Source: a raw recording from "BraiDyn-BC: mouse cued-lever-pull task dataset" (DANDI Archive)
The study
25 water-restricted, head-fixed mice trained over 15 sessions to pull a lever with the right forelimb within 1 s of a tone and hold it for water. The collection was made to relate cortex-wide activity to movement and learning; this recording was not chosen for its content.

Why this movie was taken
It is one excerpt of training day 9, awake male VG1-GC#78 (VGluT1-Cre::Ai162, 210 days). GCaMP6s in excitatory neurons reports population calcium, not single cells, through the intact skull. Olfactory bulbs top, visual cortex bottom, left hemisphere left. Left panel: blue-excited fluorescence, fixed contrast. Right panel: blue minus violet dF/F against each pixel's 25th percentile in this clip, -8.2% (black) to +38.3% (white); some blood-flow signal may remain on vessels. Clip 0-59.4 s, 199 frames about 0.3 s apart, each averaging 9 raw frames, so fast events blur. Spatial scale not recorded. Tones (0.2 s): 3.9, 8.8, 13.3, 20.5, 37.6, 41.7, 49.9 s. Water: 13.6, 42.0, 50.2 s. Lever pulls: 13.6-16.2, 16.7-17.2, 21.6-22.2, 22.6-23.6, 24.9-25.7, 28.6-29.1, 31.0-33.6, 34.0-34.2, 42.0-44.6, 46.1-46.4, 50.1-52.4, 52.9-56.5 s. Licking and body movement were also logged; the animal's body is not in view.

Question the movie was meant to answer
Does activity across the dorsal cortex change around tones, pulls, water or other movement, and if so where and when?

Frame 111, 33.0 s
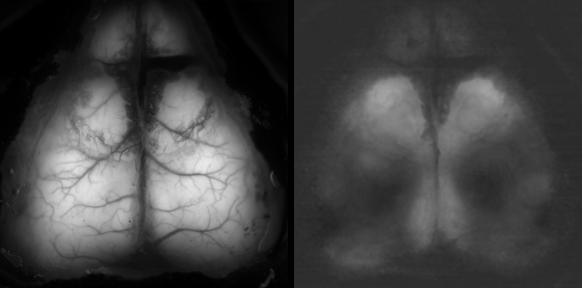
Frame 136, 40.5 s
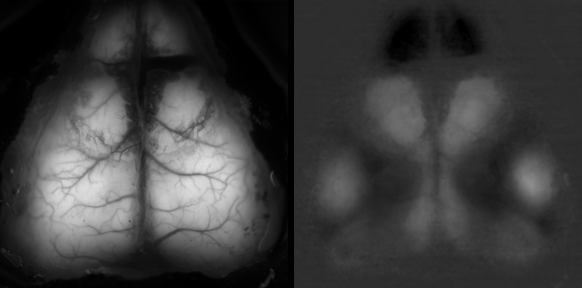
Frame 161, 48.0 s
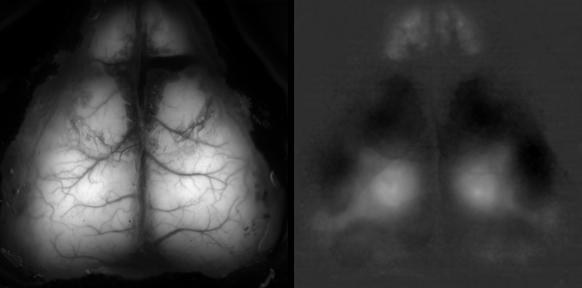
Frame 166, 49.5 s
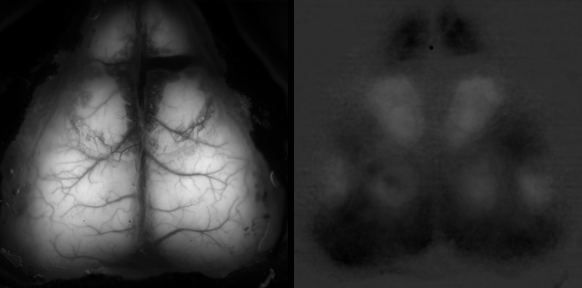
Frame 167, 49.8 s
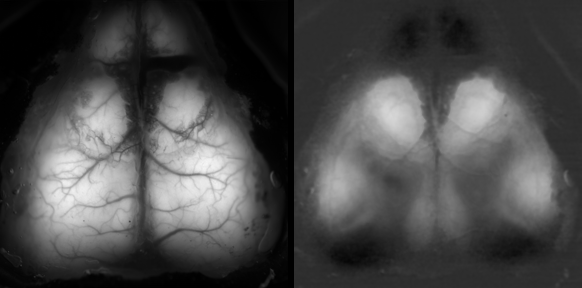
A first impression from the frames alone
Late in both unrewarded holds, a frontal surge and licking arrive about as long after pull onset as a rewarded hold lasts. Both holds show a deep trough in the posterior and limb areas with a still body, then a frontal rise and lick onset: 33.0 s with licks at 33.2 s (2.2 s into the hold), and 55.5 s with licks at 55.6 s (2.7 s into the hold). The three rewarded pulls lasted 2.6, 2.6 and 2.3 s. The mouse may be timing an expected outcome internally and then checking the spout. Two cases could easily match by chance, and the first hold also had earlier frontal surges at 30.9 and 32.1 s.

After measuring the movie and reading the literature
Late licking while a mouse rests on a lever
In two of two long unrewarded lever pulls in one minute, a mouse went quiet and then began licking over 2 s later with a burst of front-of-brain activity, but the task gives no reason to expect water then and none of three comparable pulls in other clips did the same.

What could not be tested comes first: one-minute clips do not allow the whole-session lick-time distribution, the effect of training or required hold, or a view of the paw. The cause is therefore inferred, from two holds in one mouse.

In 2 of 2 long unrewarded pulls here, sensory cortex sank, the body was still, and frontal cortex brightened within a frame of lick onset, 2.2 and 2.7 s after pull onset. The signal is real: no motion, repeated frames or relevant saturation, and uncorrected fluorescence shows the same troughs and rises. Averaging to 0.3 s hides the fine order of surge and lick. The lateral surge accompanies the late lick in only 1 of 2 holds, and the first hold had an equal frontal peak at its start.

The reward-timing reading fits the task poorly. The required pull was at most 0.4 s. Across five clips, water came within 0.2 s of recorded pull onset, and licking began within 0.1 s of it, in 12 of 12 rewarded pulls. In this clip's three rewarded holds licking stopped at 2.0-2.6 s, so the hold lasts about as long as drinking. The late lick was absent in 0 of 3 comparable single holds elsewhere, that is, none showed it: all three had licks within 0.3 s of onset. Against me, two of two similar delays would arise by chance about 3% of the time, though the window was set after looking.

I favour pauses with the lever displaced, each ended by a fresh bout. All 7 licks starting from a quiet limb area brought a limb rise of at least 10.6%, including both late ones; 5 of 6 pulls from a quiet limb area did so, the exception being the 31.0 s pull. For the 52.9 s pull this argument is weak, because limb activity was already high and falling; but that pull began 0.5 s after the last one ended. Also against a purely passive start, frontal and lateral areas surged at the 31.0 s onset. The gaps since the previous licking, 4.1 and 3.5 s, are ordinary (3 of 7 other gaps lie in 3.0-4.6 s).

Frontal surges are not specific to licking: 9 of 16 had no nearby lick-bout or pull onset, and enrichment at licks is suggestive only (p = 0.055, weaker with stricter peaks).

The nearest opened paper, PMC9671502, already describes quiet cortex before self-started pulls and learned intervals between pulls; PMC10255067 describes frontal activity before spontaneous licks. The source passages read do not report this case. What remains is two examples of late licking within a displaced-lever epoch.

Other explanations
Internal timing of the expected outcome from pull onset (first reader): about 5%. For: 2 of 2 delays are alike (2.2, 2.7 s), chance about 3% by a post hoc window. Against: required pull at most 0.4 s, water at onset in 12 of 12 rewarded pulls, 0 of 3 comparable holds in other clips.
Retry interval of about 3-4 s timed from the last attempt: about 15%. For: gaps 4.1 and 3.5 s; gaps fairly regular in #53 and #127 (CV 0.28, 0.14). Against: CV 0.57 in this clip, 0.41 and 0.35 in the same mouse's other clips; gaps 1.0-7.8 s here. Not tested over a session; an arousal or rest cycle would look the same.
Unlogged sound or event: about 3%; no tone or water is logged inside either hold.
Blood-flow, motion or display artefact: under 2%. Averaging nine raw frames cannot create the surges but hides whether frontal activity leads the lick by less than 0.3 s. The 25th-percentile baseline makes troughs negative but does not create the dips.

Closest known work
Nearest opened: PMC9671502 (passages): wide-field calcium in head-fixed mice making self-initiated lever pulls. Same: reduced movement and motor-cortex inhibition before self-started actions; four of six mice show inter-pull peaks at the 3 s lockout. Differs: intervals between pulls, not within one long pull.
PMC10255067 (passages): frontal (ALM) cells active before spontaneous licks and pulls; single cells, no hold.
PMC8860451 (passages): first licks timed from a cue to a trained 3.3 or 5 s criterion; here no such delay was trained.
PMC10492837 (passages): mice often licked before pulls whatever the outcome; cerebellum.
PMC12851927 and PMC8285666: abstracts only.
Left as new: only that a lick bout can start late inside an already displaced lever epoch, 2 cases in one mouse; no new mechanism.

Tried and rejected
Frontal surge as a lick marker: present at 6 of 10 lick bouts, shifted-null 0.32, p = 0.055; with stricter peaks 4 of 10 (p = 0.12) and 3 of 10 (p = 0.21); earlier test with 12 lick onsets 0.50, p = 0.13. Suggestive at best, and short of power.
The earlier claim that both pulls differ because limb activity falls was narrowed after baseline matching: it holds for 31.0 s, not cleanly for 52.9 s.
A fixed lick rhythm as sole cause was not adopted (gaps irregular).
Prompt licking is not universal: 51 of 62 unrewarded task pulls in 5 clips, 39 of 43 of those lasting at least 0.5 s, but only 7 of 14 in #78 day 1, mostly very brief pulls. Two of the four exceptions at 0.5 s or more are the two holds studied.
Regions are hand-placed boxes, not atlas areas.

